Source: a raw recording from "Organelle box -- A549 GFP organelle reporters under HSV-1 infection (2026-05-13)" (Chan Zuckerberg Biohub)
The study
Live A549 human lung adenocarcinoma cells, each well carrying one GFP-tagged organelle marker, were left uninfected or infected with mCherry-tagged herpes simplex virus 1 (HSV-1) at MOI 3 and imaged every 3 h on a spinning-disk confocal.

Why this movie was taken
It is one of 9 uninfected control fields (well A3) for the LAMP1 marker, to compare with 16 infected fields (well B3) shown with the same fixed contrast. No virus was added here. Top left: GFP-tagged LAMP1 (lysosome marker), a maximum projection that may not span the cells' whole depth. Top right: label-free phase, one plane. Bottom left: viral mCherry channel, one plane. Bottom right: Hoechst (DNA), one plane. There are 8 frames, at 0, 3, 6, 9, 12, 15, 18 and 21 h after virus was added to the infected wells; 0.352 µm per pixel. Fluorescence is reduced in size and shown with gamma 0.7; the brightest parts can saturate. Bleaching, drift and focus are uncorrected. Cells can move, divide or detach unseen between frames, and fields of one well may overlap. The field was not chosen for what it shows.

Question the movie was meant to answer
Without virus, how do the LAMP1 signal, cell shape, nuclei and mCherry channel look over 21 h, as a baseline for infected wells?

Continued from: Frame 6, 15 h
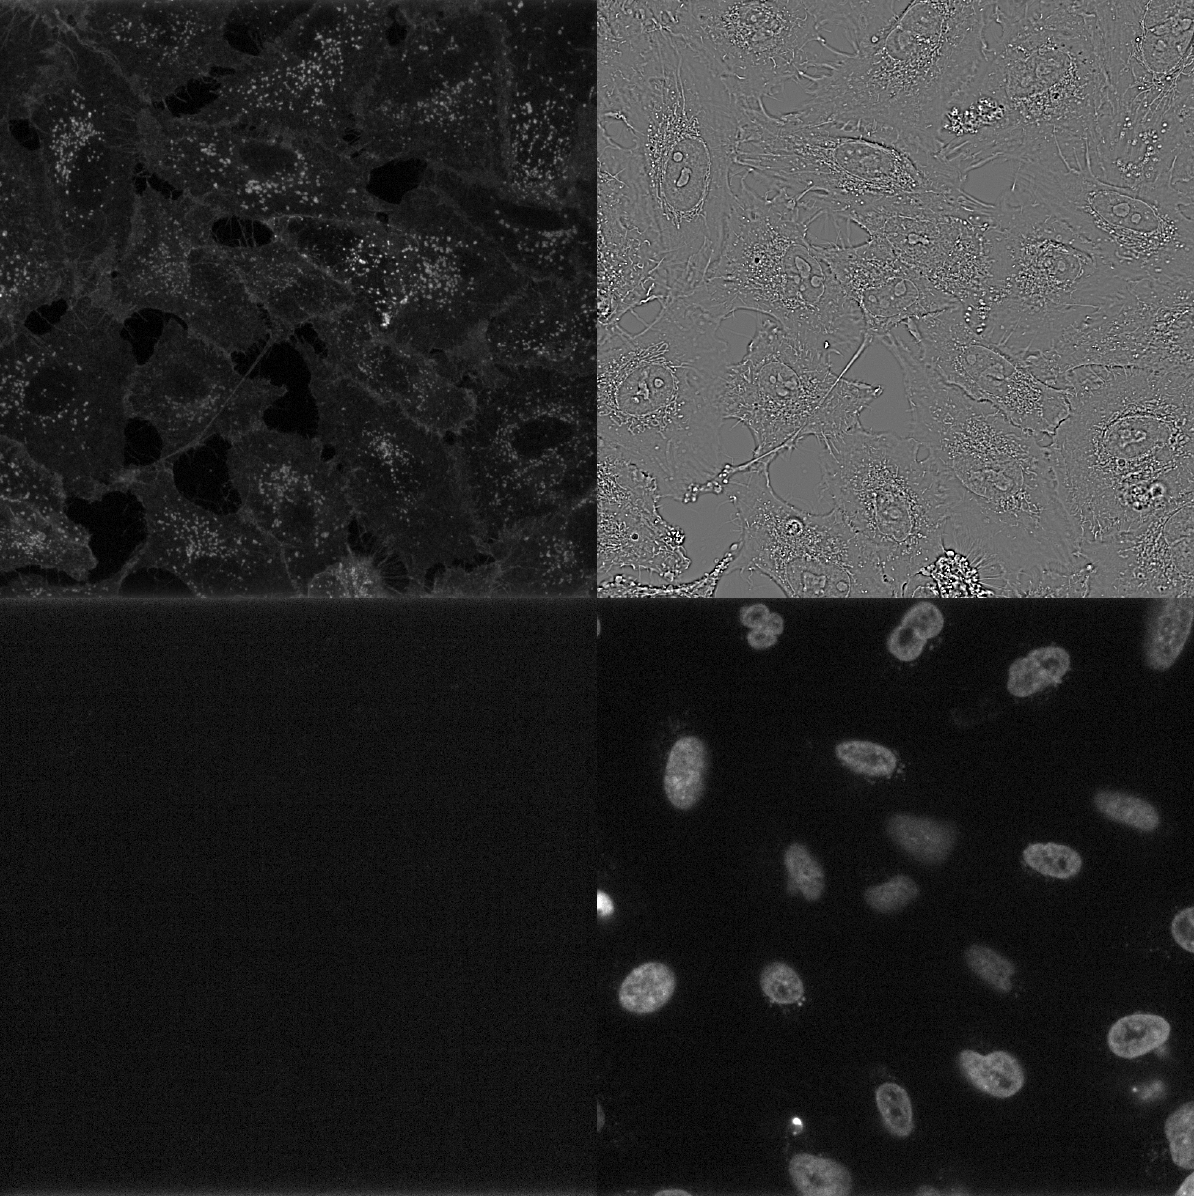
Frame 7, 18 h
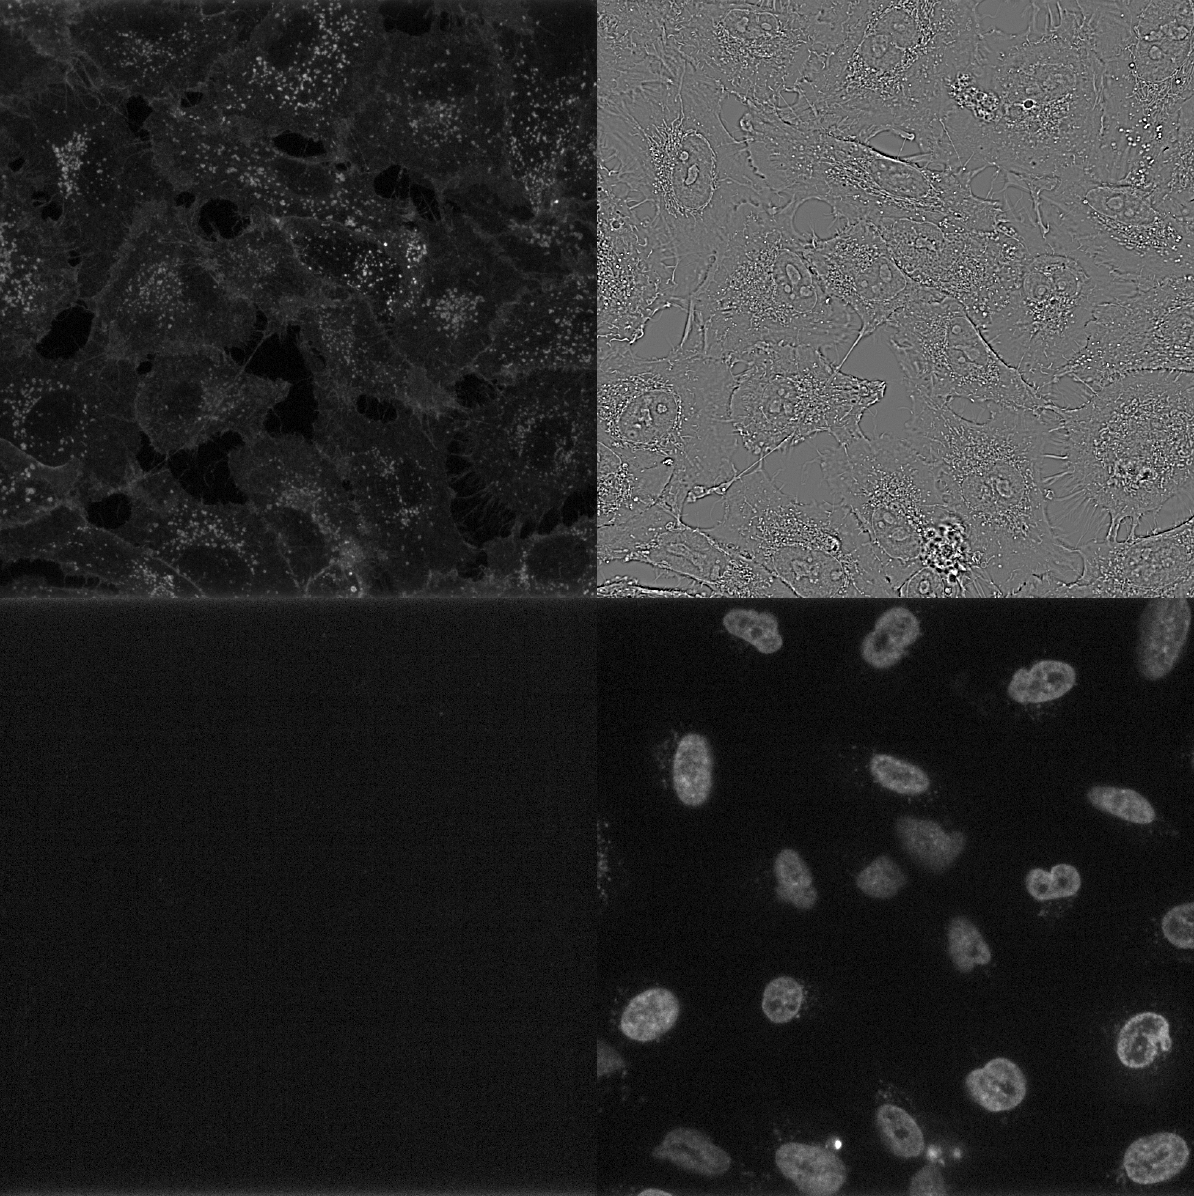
One uninfected cell has probably died. The dense cell at the lower edge is now a pile of rounded, refractile bodies with small bright DNA fragments and no intact nucleus of its own, which favours apoptosis over the mitosis left open at 15 h. The bright DNA at the left edge is gone, its fate unseen.

Elsewhere cells continue to crawl. The large cell at lower right has pulled back, leaving radial LAMP1-outlined retraction fibres across a new gap, while another cell has moved in at the lower left. Granular bodies now lie within the large cell beside its nucleus, so it has probably engulfed the debris clump; that nucleus is deeply cleft, with LAMP1 puncta crowding the cleft. The long tail still ends at its old anchor with fewer beads, though its middle is hard to follow across a neighbouring cell.

Nuclear lobing runs both ways: the many-lobed nucleus is now elongated with shallow notches, while a smooth oval one has become bilobed, with LAMP1 puncta gathered beside it. Faint Hoechst specks there overlap that cluster, so may be dye trapped in lysosomes. The daughters' nuclei remain dim, but one is now notched. The presumed engulfed DNA persists, now with LAMP1 brighter over it than around it, consistent with lysosome fusion. mCherry stays at background apart from a pin-point speck.

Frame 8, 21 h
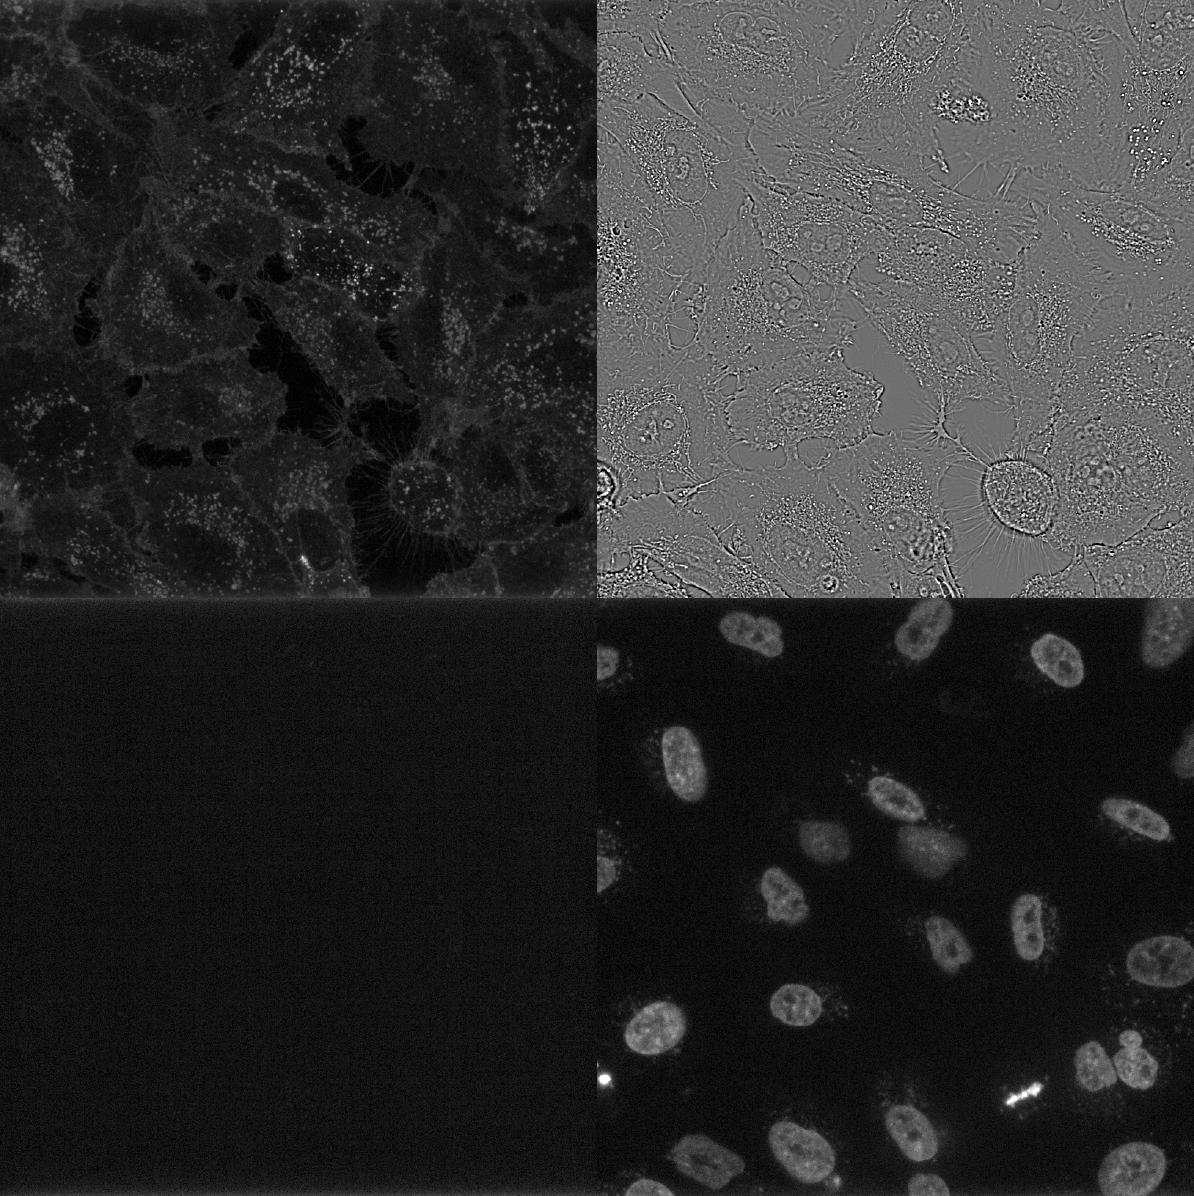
A second uninfected cell is caught in mitosis. The flat cell with a notched nucleus at lower right, the dumbbell of 9 h, has probably become the rounded cell now standing in a fresh gap, its chromosomes in a dense plate about 14 µm long, consistent with metaphase seen edge-on. Radial LAMP1-outlined retraction fibres still tether it; in other cultured cells such fibres guide daughters back into the mother's footprint (PMC7614879). Its nuclear notch evidently did not block mitotic entry.

The deeply cleft nucleus has given way to two abutting nuclei and a small round bud. A fine LAMP1 line between them resembles a cell border, which would fit a division completed between frames. A dim lobe beside that nucleus from 3 to 15 h keeps long-standing lobing or two nuclei in one cell possible. The bilobed nucleus of 18 h is now smoother and elongated, with Hoechst specks again beside LAMP1 puncta, supporting lysosomal dye trapping.

The long tail no longer reaches its daughter; at most a short remnant marks its anchor. Most of the apoptotic pile has gone, by detachment or engulfment. The presumed engulfed DNA is fainter, through digestion or focus. A rounded cell with bright DNA at the left edge remains ambiguous. mCherry stays at background, so rounding, lobing and death here need no virus.

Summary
LAMP1-bearing lysosomes digest endocytic and autophagic cargo, and motor proteins spread them outward or gather them near the nucleus. These uninfected A549 cells kept their puncta throughout, but placement varied between cells and reversed, as when a tight cluster at 9 h had loosened by 12 h. The cells migrated and spread: open area fell from about 23% at 0 h to 8% at 6 h and stayed at 5–9%, as gaps closed and others opened. One cell crossed about 70 µm between 6 and 9 h, leaving an anchored tail, and then divided. One division was probable between 6 and 9 h. The fast cell was in late anaphase or telophase at 12 h, and its daughters had respread by 15 h. A third cell stood in probable metaphase at 21 h, held by retraction fibres, and a further division between 18 and 21 h is possible. A cell at the lower edge contracted at 15 h, probably died by apoptosis by 18 h, and had mostly gone by 21 h. Several nuclei became notched or lobed, and some smoothed again. A compact DNA body, probably engulfed apoptotic debris, shrank and was faint by 21 h, with LAMP1 enriched over it late.

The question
Without virus, LAMP1 stays punctate, with a faint outline at cell edges, but the puncta dim steadily: the brightest 1% of the signal falls by about half by 21 h, while the diffuse signal falls only about a fifth. Three other uninfected fields of this well also show much larger loss in the puncta. Uniform bleaching alone cannot explain the difference; slight blurring, flattening or loss of LAMP1 from lysosomes could. Dimmer puncta alone should not be credited to infection. Cells mostly stay flat and attached; rounding accompanies division or probable death (12, 15, 18, 21 h). Most nuclei remain intact, though lobes, buds and notches appear throughout. mCherry stays at background apart from scattered pin-point specks, some near a granular heap, and one in a gap at 12 h; no cell fills with signal. The movie answers the question clearly for mCherry and qualitatively for shape, but only partly for LAMP1 amount and nuclear texture, because focus changes and this is one field.

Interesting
1. Faint Hoechst specks outside nuclei become more frequent, from about 5–17 in the first three frames to about 80 at 21 h. They coincide with LAMP1 puncta in this field and three other controls, so a lysosomal location is well supported. They are probably dye trapped in acidic lumens; DNA delivered to lysosomes or autofluorescence remains possible. Neutralising lysosomes with bafilomycin, or staining with an anti-DNA antibody, would separate these.

2. Nuclear lobing is frequent and partly reversible: a nucleus with three or four lobes at 15 h is elongated with shallow notches by 21 h, and the dumbbell nucleus of 9 h probably reached metaphase. Two abutting nuclei and a bud at 21 h may be new daughters or one lobed cell. Shape change is well supported; its cause is not. Lamin imaging every few minutes, with actomyosin inhibition, would separate mechanical deformation from division errors or phototoxicity.

3. The fast cell's trailing tail kept its tip in one place from 9 to 18 h, survived division and apparently stayed with one daughter, beading as it thinned. Retraction fibres can guide respreading (PMC7614879) and carry vesicles called migrasomes (PMC9786993); whether these beads are migrasomes is a guess. Anchoring is clear, inheritance fairly likely, function unknown. Imaging integrins and a tetraspanin every few minutes, then cutting the tail by laser, would test this.

